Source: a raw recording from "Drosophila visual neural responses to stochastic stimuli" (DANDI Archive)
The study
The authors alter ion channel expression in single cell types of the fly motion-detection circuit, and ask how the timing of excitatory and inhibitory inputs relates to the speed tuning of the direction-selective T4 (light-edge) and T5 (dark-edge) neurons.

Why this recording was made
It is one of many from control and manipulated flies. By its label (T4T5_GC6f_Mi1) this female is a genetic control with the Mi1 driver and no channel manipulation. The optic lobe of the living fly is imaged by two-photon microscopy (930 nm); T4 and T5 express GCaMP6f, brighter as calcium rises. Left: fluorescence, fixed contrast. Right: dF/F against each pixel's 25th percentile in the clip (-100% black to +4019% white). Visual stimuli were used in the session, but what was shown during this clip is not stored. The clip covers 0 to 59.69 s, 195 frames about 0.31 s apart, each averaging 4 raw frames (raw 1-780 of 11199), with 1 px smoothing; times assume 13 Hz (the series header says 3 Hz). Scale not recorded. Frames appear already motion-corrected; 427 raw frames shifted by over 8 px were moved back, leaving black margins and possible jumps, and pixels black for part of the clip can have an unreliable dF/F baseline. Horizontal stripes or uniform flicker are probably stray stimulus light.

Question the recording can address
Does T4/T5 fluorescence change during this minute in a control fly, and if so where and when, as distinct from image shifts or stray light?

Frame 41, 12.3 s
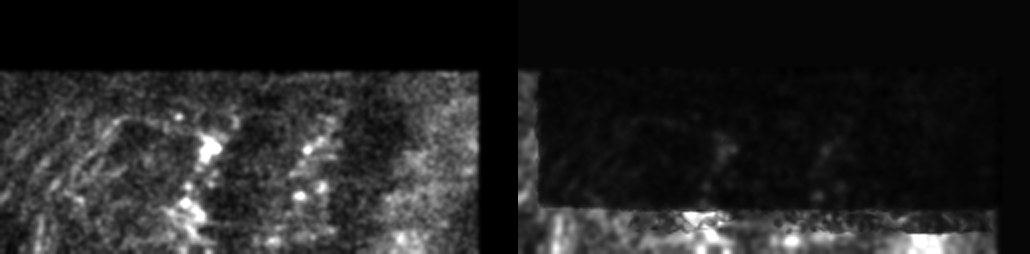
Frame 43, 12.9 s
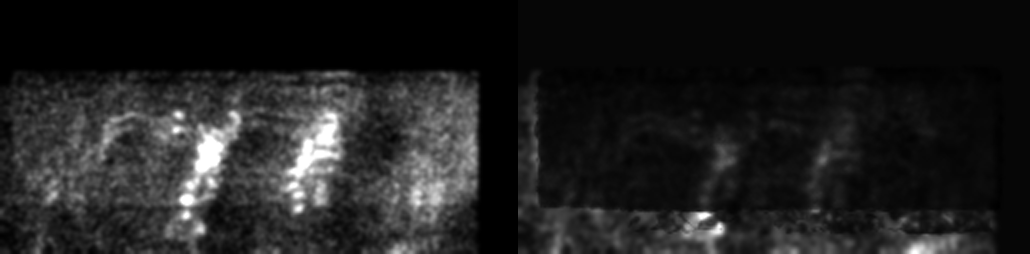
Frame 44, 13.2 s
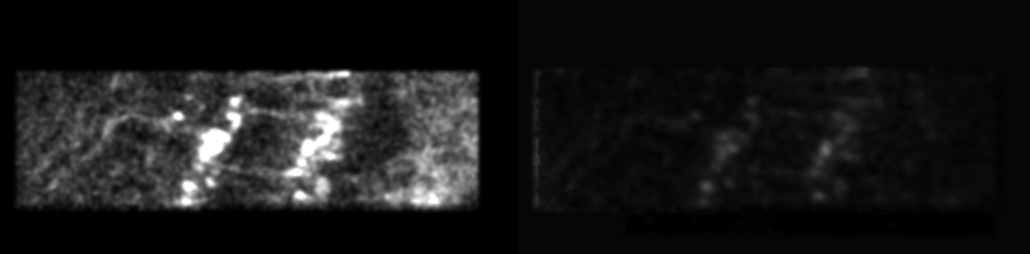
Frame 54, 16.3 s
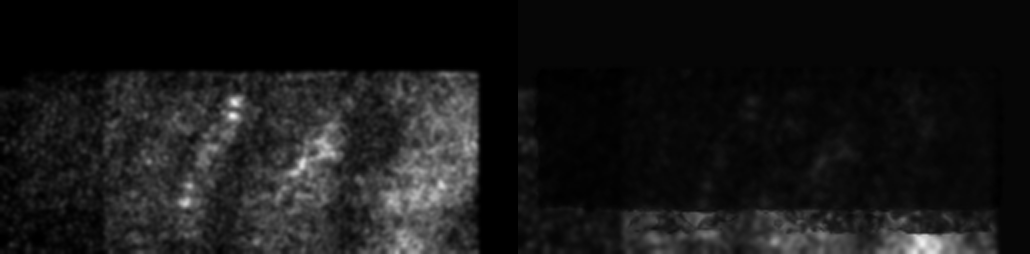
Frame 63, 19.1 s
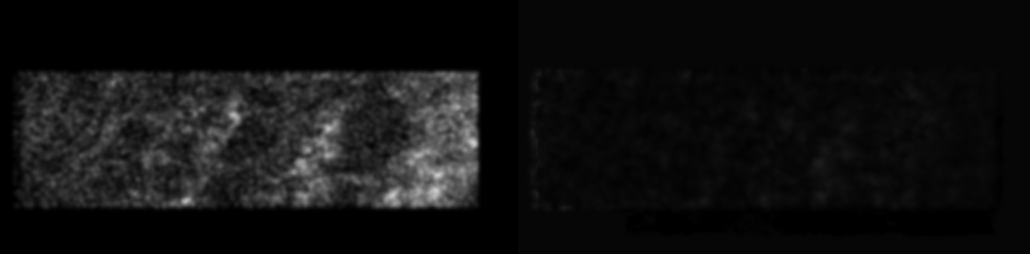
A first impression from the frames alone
Alternating sets of interleaved arbors, spaced as four successive strata would be. Frames: the two strips shine at about 12-15 and 32-35 s. At about 25 s the bright arbors are instead in the gap between the strips and just beyond the farther strip, each offset by roughly half the strip spacing. At 45-46 s a row at the edge of the same gap lights again. In spatial order the active sets read B, A, B, A. Established knowledge: T4/T5 axons end in four stacked lobula plate layers with different preferred directions. Inference: alternate layers may be recruited in turn, as oblique motion could do by driving one horizontally and one vertically tuned layer together. A depth change that exposes other arbors is the main rival.

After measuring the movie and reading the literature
Motion-detector bands light up in turn
Separate bands of motion-detecting nerve endings in a fly's brain lit up at different moments, often two bands together with an unlit one between, and the bursts came at nearly the same times in six flies, as expected if all were shown the same moving pictures; slight movement of the brain may also have helped to change which endings were seen in this fly.

Missing tests first: no stimulus log, layer label or depth stack exists for this clip, so layer identity and motion direction cannot be tested. The depth check came out partly against the reading in this fly.

Motion-detector cells T4 and T5 end in four lobula plate layers with different preferred directions (established knowledge). The first reader saw four sets of bright arbors and suspected that alternate layers were recruited in turn.

The observation holds. Across the strips, the bursts at 12-14 s and 33-34 s peak at 108-114 and 161-164 px, the burst at 25 s at 83 and 149 px, and the one at 45 s at 144 px. The order is B, A, B, A. Three of four events are clear pairs; the last is mainly one row. The A events overlap (Jaccard 0.44), A and B events do not (0.008 or less), and no rigid shift aligns the 12 s and 25 s sets. The 45 s set is less secure: a large shift brings it to r 0.49 with the 12 s set.

The main evidence for a visual origin is timing. Bursts fall near 12, 24, 34 and 46 s in six of six flies. Background light or neuropil signal is also synchronous across flies, but the synchrony of the bands survives its removal (r 0.40, p = 0.00025), and this fly matches the mean of the other five best at zero lag. That stimuli caused it is inferred.

The switch of bands is seen in four of six flies: three of three controls and one of three manipulated flies; the other two do not show it. Interleaved pairs appear in three of six. In this fly the texture of the dense band follows the active set (0.90 within sets, 0.81-0.85 between), so a small change of plane may contribute, about 20% as the main cause of the switch. In two other flies, other3 and other6, the switch occurs with no texture change beyond measurement limits, so depth is not needed in general.

Why two bands answer together is open. They rise together in two events here, but the second lags by 0.3-0.6 s in another event here and in one in other3. Which events match also differs between flies. Oblique motion is thus one possibility, alongside sweeping edges and broad tuning.

Four-frame averaging can blend positions and hide short lags, but cannot create sets that last several frames and return 20 s later.

The source paper could not be opened. The nearest opened paper, PMC5047565, already shows sublayers lit by cardinal motion and two component regions lit by diagonal motion. What remains new is slight: interleaved co-active bands in three flies, stimulus unknown.

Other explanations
1. Depth change exposing other arbors: about 20% as the main cause of the site switch in THIS movie, below 5% for the burst timing. For: dense-band texture follows the sets (A-A 0.90, B-B 0.90, A-B 0.81-0.85), and texture left of the strips falls to 0.38 between 12 s and 25 s. Against: cross-fly timing; switch without texture change in other3 and other6. A depth reference for main does not exist, so this cannot be closed here.
2. Lateral shift or registration error: about 1%. Against: a check for 12 s versus 25 s and A-A recovery; weaker for 12 s versus 45 s (r 0.49 after a shift).
3. Stray stimulus light: about 1% for the sites. For: background traces are themselves synchronous across flies (r 0.27, p = 0.00025), which could be stray light or neuropil signal. Against: synchrony of the strata survives background regression, and sites are punctate and band-specific.
4. Cardinal edges with broad tuning, an edge sweeping retinotopically through two layers, ON/OFF responses, or residue of the previous response, rather than oblique motion: about 50%. For: lags of 0.3-0.6 s in two events; set A outlasts its burst. Against: simultaneous rise in main events 1 and 2.
5. Spontaneous alternation: about 1%. Against: a check.

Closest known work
Nearest, PMC5047565 (Yue et al. 2016, opened): T4/T5 terminals with GCaMP5; cardinal gratings light separate lobula plate sublayers, and 45-degree diagonals light regions overlapping those of the two component directions (e.g. 34.8% and 48.1%), hardly the other two. Same: selective recruitment of sublayers, two at once for oblique motion. Differs: stimulus known there, unknown here. Left over here: only that co-active bands can be interleaved in 3 flies; I did not see this stated in the passages read.
PMC8769539 (opened): layers A and B hold diagonally tuned cells, C and D up and down; heads tilted about 30 degrees. Same: gives a reason why one direction could drive two layers. Differs: single-unit tuning.
PMC10522332 (opened): 930 nm imaging at 6-13 Hz, T4/T5 sorted by light and dark edges. Same: comparable method. Differs: no layer map in the passages read.
PMC12488493 (abstract only): eye structure sets T4/T5 directions.

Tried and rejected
Tests that could not be run: layer identity (no label or stack), stimulus direction (no log), absolute depth in main, remaining raw frames.
Run: rigid-shift rescue; texture as a depth check, which came out partly against the reading in main and for it in other3 and other6; background regression for stray light; within-event split reliability and second-band strength in all six flies; NMF on three other movies, giving band-shaped components.
Projection, averaging and excerpting: each frame averages 4 raw frames (0.31 s), so raw frames in two positions can be blended (seen as dim margins, e.g. frames 80, 113, 116) and lags below 0.3 s are hidden; averaging cannot make a set last 4-6 frames and return 20 s later. It is a single-plane recording, so no projection was involved beyond optical section thickness. The 60 s excerpt leaves each event without a repeat of the whole cycle. The dF/F panel was not used because of black margins. Frames 58, 70 and 138 registered badly and took neighbours' shifts. The quiet-window maximum in main reached 0.46 because of set A's slow decay; the 25 s and 45 s second bands (0.48 and 0.24) do not clear it convincingly by amplitude, and rest on position and split reliability.

